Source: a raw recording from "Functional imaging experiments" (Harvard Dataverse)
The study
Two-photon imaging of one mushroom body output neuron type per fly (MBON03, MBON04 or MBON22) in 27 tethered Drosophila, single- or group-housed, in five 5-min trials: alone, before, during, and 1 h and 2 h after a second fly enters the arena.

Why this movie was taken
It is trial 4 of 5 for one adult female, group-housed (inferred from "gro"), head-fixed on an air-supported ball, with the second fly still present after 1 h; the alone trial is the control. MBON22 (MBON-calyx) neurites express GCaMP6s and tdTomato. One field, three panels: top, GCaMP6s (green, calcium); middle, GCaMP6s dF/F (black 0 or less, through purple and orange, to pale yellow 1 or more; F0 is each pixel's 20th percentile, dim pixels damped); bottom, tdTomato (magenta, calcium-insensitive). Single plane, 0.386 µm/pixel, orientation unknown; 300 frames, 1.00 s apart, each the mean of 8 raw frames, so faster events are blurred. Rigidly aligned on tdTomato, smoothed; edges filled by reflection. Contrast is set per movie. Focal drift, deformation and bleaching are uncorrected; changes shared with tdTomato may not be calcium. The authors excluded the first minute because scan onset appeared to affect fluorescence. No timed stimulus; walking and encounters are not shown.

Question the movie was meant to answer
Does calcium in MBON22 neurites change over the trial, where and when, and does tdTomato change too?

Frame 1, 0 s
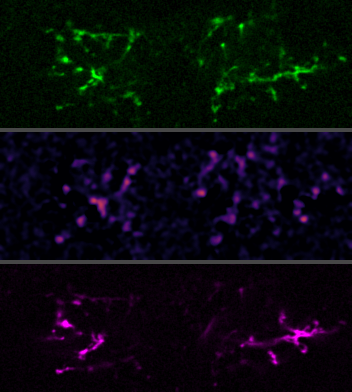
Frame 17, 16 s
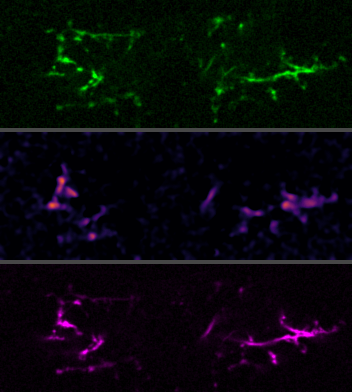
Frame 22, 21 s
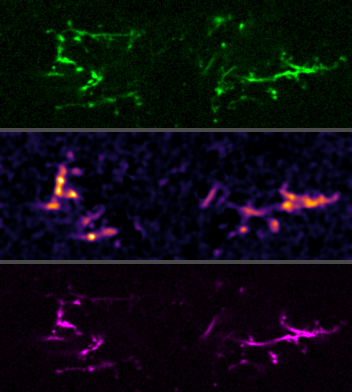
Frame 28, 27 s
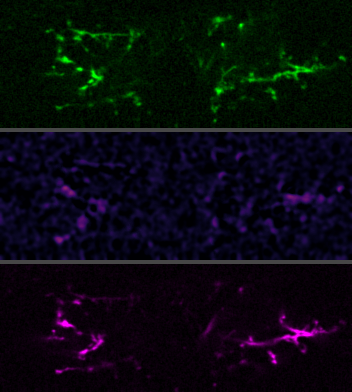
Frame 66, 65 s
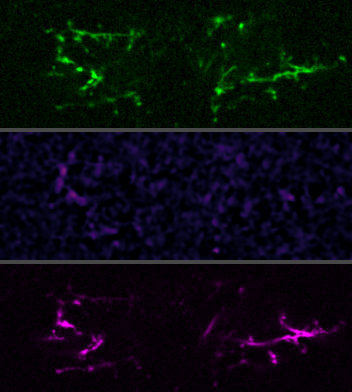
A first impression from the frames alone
Two neurite populations with different reporter ratios and different calcium behaviour. Seen: several twigs are bright in GCaMP6s and almost absent in tdTomato, while the oblique neurite is clear in tdTomato and weak in GCaMP6s. The tdTomato-rich neurites carry the shared rises (21, 59, 154, 206 s) and the tdTomato-poor twigs hardly follow. That reporter ratio predicts response is not expected if all branches are one uniformly filled cell. Inference: a second labelled cell, a dendrite-axon or other compartment difference, high resting calcium already near indicator saturation, or different targeting of the two reporters. The last alone would explain the ratio but not the timing.

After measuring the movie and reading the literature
Two neurite sets in one "single-cell-type" recording
In one fly, recordings meant to show a single type of brain neuron contain two sets of branches that differ about six-fold in the balance of their two dyes and have largely unrelated calcium activity, possibly because a second kind of cell is also labelled, which was not tested.

What could not be tested comes first: no single-cell labelling, driver, genotype, z-stack or second fly was available, so the number of cells is inferred. Every count below comes from five recordings of one fly.

The recording is labelled as one mushroom body output neuron type, MBON22, carrying a calcium reporter and a calcium-insensitive red marker. Uniformly filled branches should share one resting colour ratio. They do not: 15 ROIs are red-rich and 24 red-poor, about six-fold apart, with few pixels between. The split recurs in all five trials.

The ratio predicts activity. Red-rich neurites rise and fall together on both sides (r=0.96) with little matching red change. After removing what red predicts, 15 of 15 rich ROIs follow their shared signal and 24 of 24 poor ROIs do not, although a 10% contribution would have been recovered. Sorting ROIs by activity alone, blind to colour, reproduced the colour class for 39 of 39 ROIs here and 160 of 162 in the other four movies.

The separation has limits. At 2 h only 11 of 27 poor ROIs are free of the rich signal. Without red correction many poor ROIs correlate with focus changes in three trials. A few intermediate ROIs fit neither class, and another clustering method failed in three movies.

The red-poor neurites are not silent. In the alone trial all 27 dim more in green than in red, by about 30%, while red-rich neurites brighten by 28%. A genuine movement in another trial dimmed both dyes. Many poor ROIs also dim at scan onset in three trials, but rich ROIs share this in two of them, so onset distinguishes the sets only here. These falls argue against saturation.

Could processing have made this? The floored dF/F panel was not used. Rigid alignment, smoothing and eight-frame averaging blur and mix neighbours, which should merge two classes rather than create them, but averaging hides faster shared events. A single plane cannot show which neurites connect.

The simplest account is two labelled cell types. Aso et al. (PMC4273437), the nearest paper opened, found one MBON22 per hemisphere with bilateral terminals, and found that different reporters in one driver reveal different extra cells. New here is the live link between reporter ratio and calcium activity, in one fly. Left versus right MBON22, or compartments of one cell, remain possible.

The observation is confirmed. Of the reader's explanations, a second cell is favoured but unproven, saturation disfavoured, and dye targeting alone insufficient. If masks pooled both sets (unknown, source paper not found), they would mix different signals.

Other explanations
1. Left and right MBON22, each with bilateral terminals (about 20%). For: one cell per hemisphere, bilateral crepine terminals (Aso 2014); gives two signals on both sides. Against (inference): the same genotype should not give a six-fold ratio difference, and an ipsi/contralateral asymmetry would be expected rather than a lateral/medial pattern. Untested.

2. Compartments of one cell type with different reporter targeting or content (about 20%). For: trafficking can alter a ratio, calcium can be compartmentalised, and the partial sharing at 2 h (poor gain 0.27) fits incomplete isolation. Against: gain about 0 in 4 of 5 movies with sensitivity near 0.1; opposite change in alone; published MBON22 dendrites and terminals lie in different neuropils. The imaged neuropil is not stated, so not excluded.

3. Poor neurites saturated by high resting calcium (under 5%). Against: 27 of 27 fall more in green than red in alone, and green dips at scan onset in 24/27, 14/24 and 18/27 poor ROIs (alone, 1 h, 2 h) with red above 0.8. A saturated reporter should stay nearly flat.

4. Optical or processing artefact (about 5%): bleed-through, dF/F floor, focus, noise. The floored dF/F panel was not used, injections were recovered, poor neurites are comparably bright in green. Focus does explain much of the raw poor-neurite fluctuation, so the zero gain depends on red regression in alone and during.

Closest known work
Nearest: PMC4273437 (Aso 2014), passages opened. Same: MBON22 = MB-CP1, one cell per hemisphere, dendrites in calyx, peduncle and lateral horn, terminals bilateral in crepine; different reporters in one split-GAL4 line reveal different extra cells. Differs: fixed tissue, reporter effect illustrated in other lines, no calcium. Left as new: in live two-colour imaging of one fly, a six-fold reporter-ratio split that predicts which neurites share calcium activity.

PMC11759409 (split-GAL4 resource), passages opened: warns of off-target cells and of effectors and insertion sites differing in strength and specificity. No calcium; no MB622B passage found.

PMC7909955 (MB connectome), passages opened: lists MBON22, no useful arbor detail in those passages.

PMC10945696 and PMC11778931, searched inside for MBON22 and MB622B: no match.

PMC7541083 (local activity in APL), abstract only in search results, not opened: a precedent for compartmentalised activity in one fly neuron.

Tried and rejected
- Bleed-through as the main source of poor-neurite red: rejected, it fades with rich red.
- Lack of sensitivity in poor neurites: rejected by injection.
- Saturation: disfavoured by the falls.
- My first-draft idea that the scan-onset effect distinguishes the sets in general: withdrawn. It does so only in the main movie (poor 14/24, rich 0/15); in alone and 2 h many rich ROIs dip too.
- Average-linkage blind clustering: failed in 3 of 5 movies by isolating one or two ROIs; k-means agreed with the ratio class.
- An apparent +0.32 poor-green rise at frame 22 is recovery from the onset dip; against a centred baseline it is +0.02.

